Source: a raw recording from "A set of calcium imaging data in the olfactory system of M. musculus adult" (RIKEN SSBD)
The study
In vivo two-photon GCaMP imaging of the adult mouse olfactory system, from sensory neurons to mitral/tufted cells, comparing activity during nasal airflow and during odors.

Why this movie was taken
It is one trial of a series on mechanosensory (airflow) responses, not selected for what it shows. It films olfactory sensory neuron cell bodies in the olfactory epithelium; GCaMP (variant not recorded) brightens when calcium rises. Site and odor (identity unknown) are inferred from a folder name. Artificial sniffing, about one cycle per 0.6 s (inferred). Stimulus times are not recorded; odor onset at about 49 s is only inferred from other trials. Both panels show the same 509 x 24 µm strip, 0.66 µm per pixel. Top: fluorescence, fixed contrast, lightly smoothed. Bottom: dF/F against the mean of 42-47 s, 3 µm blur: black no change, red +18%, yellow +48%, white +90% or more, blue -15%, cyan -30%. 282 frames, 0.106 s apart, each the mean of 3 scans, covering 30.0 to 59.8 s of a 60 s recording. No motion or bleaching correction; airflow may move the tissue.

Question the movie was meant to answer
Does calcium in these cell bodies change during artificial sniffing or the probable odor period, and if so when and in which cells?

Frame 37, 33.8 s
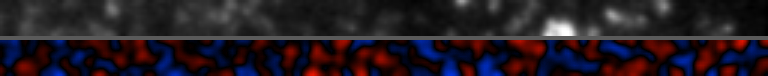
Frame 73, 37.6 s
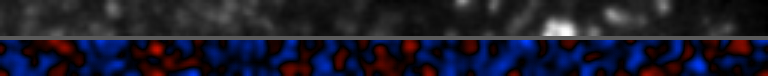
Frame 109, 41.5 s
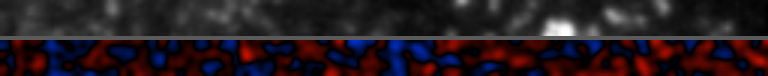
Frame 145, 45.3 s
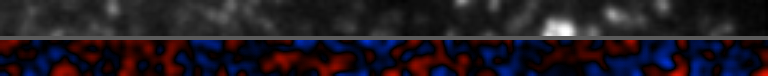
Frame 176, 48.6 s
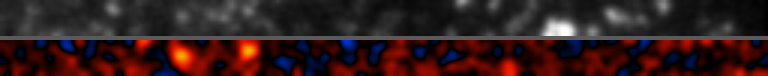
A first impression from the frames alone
The mid-strip responder seems to pulse out of phase with the sniff: dim at shared crests, relatively bright at shared troughs. Seen: before the odor period this site is near or above reference when most tissue is low (31.7, 33.4, 41.9, 43.6 s) and below reference when most tissue is high (42.7, 44.4, 47.0 s). During the response it looks weaker at the crests of 49.8 and 58.8 s than in the flanking low-phase frames (49.5, 50.4, 58.7 s), while the two leading somata are strongest at those crests. The 54.6/54.9 s pair does not show this clearly. Inference: rhythmic movement in depth predicts opposite signs for cells above and below the focal plane, whereas a single excitatory airflow pulse predicts the same sign. If real, this is a discriminator inside this recording for the question the notes leave open. A real phase-shifted or airflow-suppressed calcium signal would be the more surprising alternative.

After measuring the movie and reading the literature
Mid-strip smell neuron is not out of step
One odor-responding nerve cell in the mouse nose looked as if it dimmed each time the surrounding tissue brightened with a sniff, but averaging 90 sniffs before the probable odor, over three recordings of the same field, shows no such opposite pulsing, so the pattern most likely came from a few noisy frames.

The claim needs a negative sniff-cycle average at one odor-responding sensory neuron in the nasal epithelium. That test came out against it: 0 of 6 averages (three trials, before and during the odor response) show antiphase with an interval excluding zero. Telling movement in depth from airflow-suppressed calcium would need a z-stack or a calcium-insensitive label, which do not exist here.

The cited frames are mostly real. After detrending, all seven cited pre-odor frames have the opposite sign to the strip (r -0.79). In the response, one of three pairs is clearly as described.

They do not represent the recording. The strip pulses at 1.67 Hz in all three movies, matching a 0.6 s sniff. In the 24 displayed pre-odor frames the cell correlates with the rest of the strip at -0.32; in the 146 undisplayed frames at +0.12. The color panel gives -0.34 and +0.17. So excerpting frames, not the biology, most likely made the pattern: the cell is dim, with 6-8% frame noise, and one site was noticed among many. Pooled over 90 sniffs before odor its amplitude is +0.4% (-0.6 to 1.4), and over 51 response sniffs +0.8% (-0.3 to 1.9), against +2.8% nearby. Averaging three scans per frame and smoothing could weaken a pulse but did not hide others: an injected 5% antiphase pulse was recovered, and three other sites read about -3.5% before odor.

Several results go against this reading. Random sets of 24 frames are as negative as the displayed set only 3.7% of the time, before allowing for site choice. The main movie alone cannot exclude a weak antiphase of 2-3%, and its 42-48 s window, where most cited frames lie, reads -1.9% (-5.6 to 1.6). A quarter-cycle component of -2.1% appears in the main movie, but not by itself in the other two; pooled it is -1.1% and the surrounding ring has -0.8%. Sideways movement explains only part of the near-flat signal, though 17 of 70 equally dim discs are also within 1% of zero.

The three antiphase sites repeat, in 17 of 18 averages, and a 0.13-0.17 pixel sniff-locked shift is present. Movement is the likely cause there but is untested, and I make no claim about them. All trials share one field, so nothing extends beyond it.

The record has no text on this, and the probable source paper was not in the open collection. The nearest paper opened, PMC7378796, tests sniff-locking of sensory terminals by cycle averages against shuffled onsets. Nothing new remains.

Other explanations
Movement in depth making this cell antiphase (about 4%): needs a negative cycle average; 0 of 6 found. Needs a z-stack to exclude depth effects altogether; not available. Antiphase sites elsewhere, with a 0.13-0.17 px vertical sniff-locked shift, show such pulses can occur; their cause (sideways or depth movement, or calcium) is untested.
Airflow-suppressed calcium in this cell (about 1%): same negative test; no calcium-insensitive channel.
Quarter-cycle phase shift (about 4%): pooled -1.12% [-2.11, -0.22] before odor, but the annulus shows -0.82, 1 of 3 trials is individually significant, and 13 of 180 grid discs (7%) exceed 1.1%. Response -0.46 [-1.51, 0.68] neither shows nor excludes it.
Whole-strip pulse as calcium or movement: not settled. Brightness gain explains 37-42% of the pulse map, 43-52% with gradients.

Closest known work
Nearest opened: PMC7378796 (passages). Same: sniff-locked GCaMP6f in mouse olfactory sensory neurons tested by cycle averages against shuffled onsets. Differs: axon terminals in the bulb, natural breathing, motion-corrected; it calls sensory neuron locking variable. Nothing is left as new here.
PMC7335155 (opened, passages): imaging of sensory neuron cell bodies in the epithelium with motion correction; odor mixture antagonism; no airflow antiphase in passages read.
PMC9354957 (opened, passages): thinned-bone imaging of the same cell type; mentions mechanosensory properties; no cycle-phase result seen.
PMC7318612 (opened, passages): during running, one synapse dims while another brightens and movement in depth is the concern; cortex, not nose.
PMC6597857 (abstract opening only): artificial inhalation, two-photon imaging of bulb cell types.

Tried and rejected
Cycle average by trial, by 6 s window and pooled; all-frame correlation; disc radii 3-10 px and annulus; decoded color panel (decoding agrees with fluorescence, r 0.97-0.98): none gives antiphase. Color panel crest frames with the cell below reference: 21, 17, 24 of 48; trough frames above: 22, 29, 17 of 48. No duplicated frames; saturation about 0.1% of pixels. Circular-shift SDs in a check were not used as a null, because a shifted rhythm stays rhythmic. The three antiphase sites were picked after seeing maps of all three movies, so they serve only as sensitivity controls. A check failed on a print error; a check output was cut, completed by; a check paper unavailable. Not possible here: z-stack, calcium-insensitive label, airflow trace.

